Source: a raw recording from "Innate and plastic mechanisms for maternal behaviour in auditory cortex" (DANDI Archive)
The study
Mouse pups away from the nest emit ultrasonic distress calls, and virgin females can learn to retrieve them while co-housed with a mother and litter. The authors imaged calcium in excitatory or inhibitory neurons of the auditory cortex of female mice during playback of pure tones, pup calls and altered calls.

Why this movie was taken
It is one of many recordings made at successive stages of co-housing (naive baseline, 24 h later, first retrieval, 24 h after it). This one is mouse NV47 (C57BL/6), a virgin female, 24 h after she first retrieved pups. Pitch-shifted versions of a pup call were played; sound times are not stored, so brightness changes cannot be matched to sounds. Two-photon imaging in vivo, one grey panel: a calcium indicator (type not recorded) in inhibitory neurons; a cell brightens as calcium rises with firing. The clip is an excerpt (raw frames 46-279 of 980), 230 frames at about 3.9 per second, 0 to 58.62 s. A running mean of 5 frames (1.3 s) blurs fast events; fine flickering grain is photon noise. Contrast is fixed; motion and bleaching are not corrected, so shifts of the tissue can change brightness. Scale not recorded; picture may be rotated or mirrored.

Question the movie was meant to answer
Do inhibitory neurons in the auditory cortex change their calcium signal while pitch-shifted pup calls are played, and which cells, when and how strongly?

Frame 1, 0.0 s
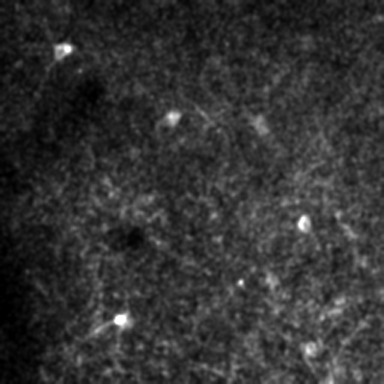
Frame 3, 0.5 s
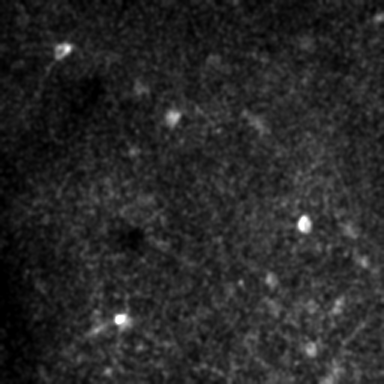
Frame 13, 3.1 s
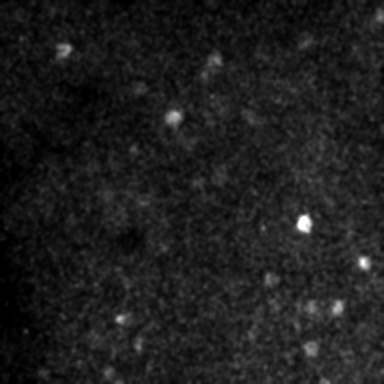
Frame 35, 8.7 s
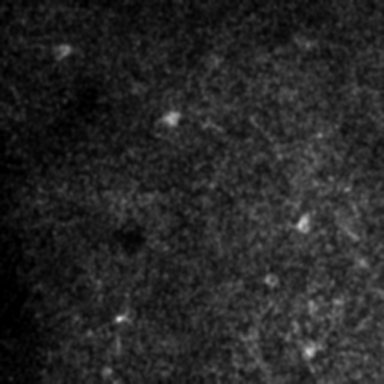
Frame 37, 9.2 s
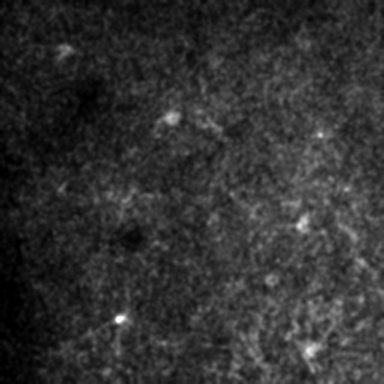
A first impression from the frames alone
Different beats of the clock seem to recruit different structures. Seen: the interneuron by the upper vessel-like patch is bright at the start, again near 20.2 and 30.5 s with a lag, and clearer near 51.5 s, but stays modest at 9.5 and 40 s. The small spot is sharp at 0, 20 and 30 s, absent near 9.5 and 40 s and doubtful at 50 s. The compact soma is strong at 20 and 30 s and weak at 40 s. Three structures favouring overlapping beats is more than one cell adapting. Inference: beats could differ in call pitch, so recruitment could reflect tuning; focal depth or brain state could instead gate all three.

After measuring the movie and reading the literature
Sound-timed pulses recruit different inhibitory-neuron structures
In one mouse that had learned to retrieve pups, brightness pulses that come every ten seconds light up inhibitory cells unequally: of the three structures named, one cell stays silent at the second and fifth of six pulses, a small spot is weak then, and the third responds at every pulse, but whether call pitch is the reason could not be tested.

The test that would settle this, sorting pulses by call identity in the full recording, cannot be run: sound order is not stored and the clip holds six pulses. The indirect test, recruitment repeating every three pulses, came out against the idea in this movie.

The clock itself is firm. Every 10.24 s (40 raw frames) the field brightens. 17 of 17 complete pulses in three pitch movies from three mice fall at the same raw phase; in the other-stimulus movies it is 4, 3 and 0 of 6. A clock counted from acquisition start and shared by animals is best explained by triggered playback (inference).

The three named structures do not behave alike. The upper interneuron (A) responds at pulses 1, 3, 4 and 6 (z 6.5-21.8) and is silent at 2 and 5. The small spot (B) is strong at 1, 3 and 4, clear at 6, weak at 2 (z 2.3 locally, 3.8 field-wide) and nil at 5. The compact soma (C) responds at all six and is only smaller at 40 s, so it leaves the subset. Another spot (P) is largest at pulse 2. The secure statement is thus narrow: one interneuron of the three is silent at a pulse that strongly drives the field, C and P, which a single common gain cannot give. The pattern survives changes of ROI size and no surround subtraction.

Pitch as the cause is untested. The label '71bpitch_6st_3st_9st' suggests three shifts; if cycled, pulses 2 and 5 would be one call. Two other mice have field pulses suited to that, and three mice pooled give post hoc p 0.0005 on log amplitude but 0.028 or 0.21 on ranks. In this movie field amplitude (p 0.67), maps (13 of 15) and unselected ROIs (6 of 15) show no cycle. Pulse 5 is among the weakest two in 20 of 26 responsive ROIs; its partner is pulse 2 in 9 and pulse 4 in 8. A general lapse at pulse 5 with chance variation elsewhere is therefore at least as likely.

Could processing have made it? The 1.3 s running mean blurs lags, and the excerpt cuts pulse 1 and limits each pair to two; neither would silence A at pulse 2. Lateral shift is small until pulse 6. Depth was checked only by a noisy texture proxy: pulse 2 matches 3, 4 and 6; pulse 5 differs slightly.

Nearest opened paper: PMC6997498, heterogeneous preferences among neighbouring auditory cortex neurons. What remains new is one descriptive case with pup calls. The source paper could not be opened.

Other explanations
1. Trial-to-trial variability, adaptation or brain state, about 50%. For: pulse 5 is among the weakest two in 20 of 26 responsive ROIs and could be a general lapse; 4+5 is as common a weak pair as 2+5; A's first response is over twice its later ones; no three-pulse repeat here. Against: A fails at pulse 2, when field, C and P are strong, and recovers at 3, 4 and 6, so simple decline is not enough.
2. Focal depth or movement, about 10%. For: about 2 px drift at pulse 6; fine processes look different between pulses; pulse-5 texture is somewhat unlike pulses 3, 4 and 6 (noise-corrected r 0.84-0.90), which depth or a different set of neurites could give. Against: at pulse 2, where A is silent, noise-corrected texture matches pulses 3, 4 and 6 (r 0.96-1.00); between-pulse texture is alike throughout (r 0.47-0.51). This is a proxy on noisy data (raw r 0.24-0.38); axial motion was not measured directly.
3. Neuropil bleed: can explain some of B's 9.5 s signal (z 2.3 locally, 3.8 field-wide), not its sharp responses elsewhere; under 5%.
4. Photon noise or display, under 2%.
5. One common gain: sufficient for C's weak 40 s response, and perhaps for B and A at pulse 5; not for A at pulse 2 or for P.

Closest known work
Nearest opened: PMC6997498 (passages): neighbouring layer 2/3 neurons in mouse auditory cortex have heterogeneous best frequencies, citing Maor 2016; its abstract also covers parvalbumin neurons. Same: neighbours prefer different sounds. Differs: tones and training, targeted spiking recordings. Left as new: only one descriptive example with pitch-shifted pup calls in a newly retrieving virgin.
PMC4460767 (opened at passages): interneuron classes differ in tuning (parvalbumin broad, somatostatin sharper, VIP often intensity-selective). Same: cell-specific preference in interneurons. Differs: tone pips, anaesthetised.
PMC5830453 (opened at passages): neurons tagged by pup ultrasound in mothers respond broadly to other pup calls. Differs: not interneuron-specific, no pitch shifts returned.
PMC7677212 (source, not openable; abstract excerpt): same preparation, inhibitory tuning to call tempo.
PMC4641469 (not opened; opening seen): interneurons in stimulus-specific adaptation, relevant to rival 1.
PMC8387235, PMC13321355 and PMC11538960 (opened at passages): maternal co-housing or call selectivity; no pitch-shift interneuron imaging in the passages returned.

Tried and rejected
- A three-pulse repeat in the main movie: not found in response maps (13 of 15), unselected ROIs after gain removal (6 of 15) or field amplitude (p 0.67). The same map test ranks period 3 first of 15 in NV25, so it can detect a repeat; NV41 was 4th. Pulse 1 is truncated and its baseline is a fallback, which weakens the test here.
- An excess of the A/B pattern among unselected ROIs: not found (2+5 weakest in 9 of 26, 4+5 in 8 of 26; exact silence at 2 and 5 in 4 of 51, of which one lies on C's process).
- Cycles of 2, 4 or 5 over the pitch movies: joint p 0.54-1.0. Control: other-stimulus movies give no joint three-cycle (p 0.46), but p 0.08 in the form with free labels, and 0.047 for cycle 4, so p near 0.03 is weak.
- My first draft said B skips pulse 2; a check shows a weak response, so this was narrowed.
- Focal shift: resting texture unchanged, pulse 2 unchanged, pulse 5 slightly different.
- A check failed on a software argument; rerun as a check. Source paper and Cohen & Mizrahi 2015 (PMC6795264) could not be opened.

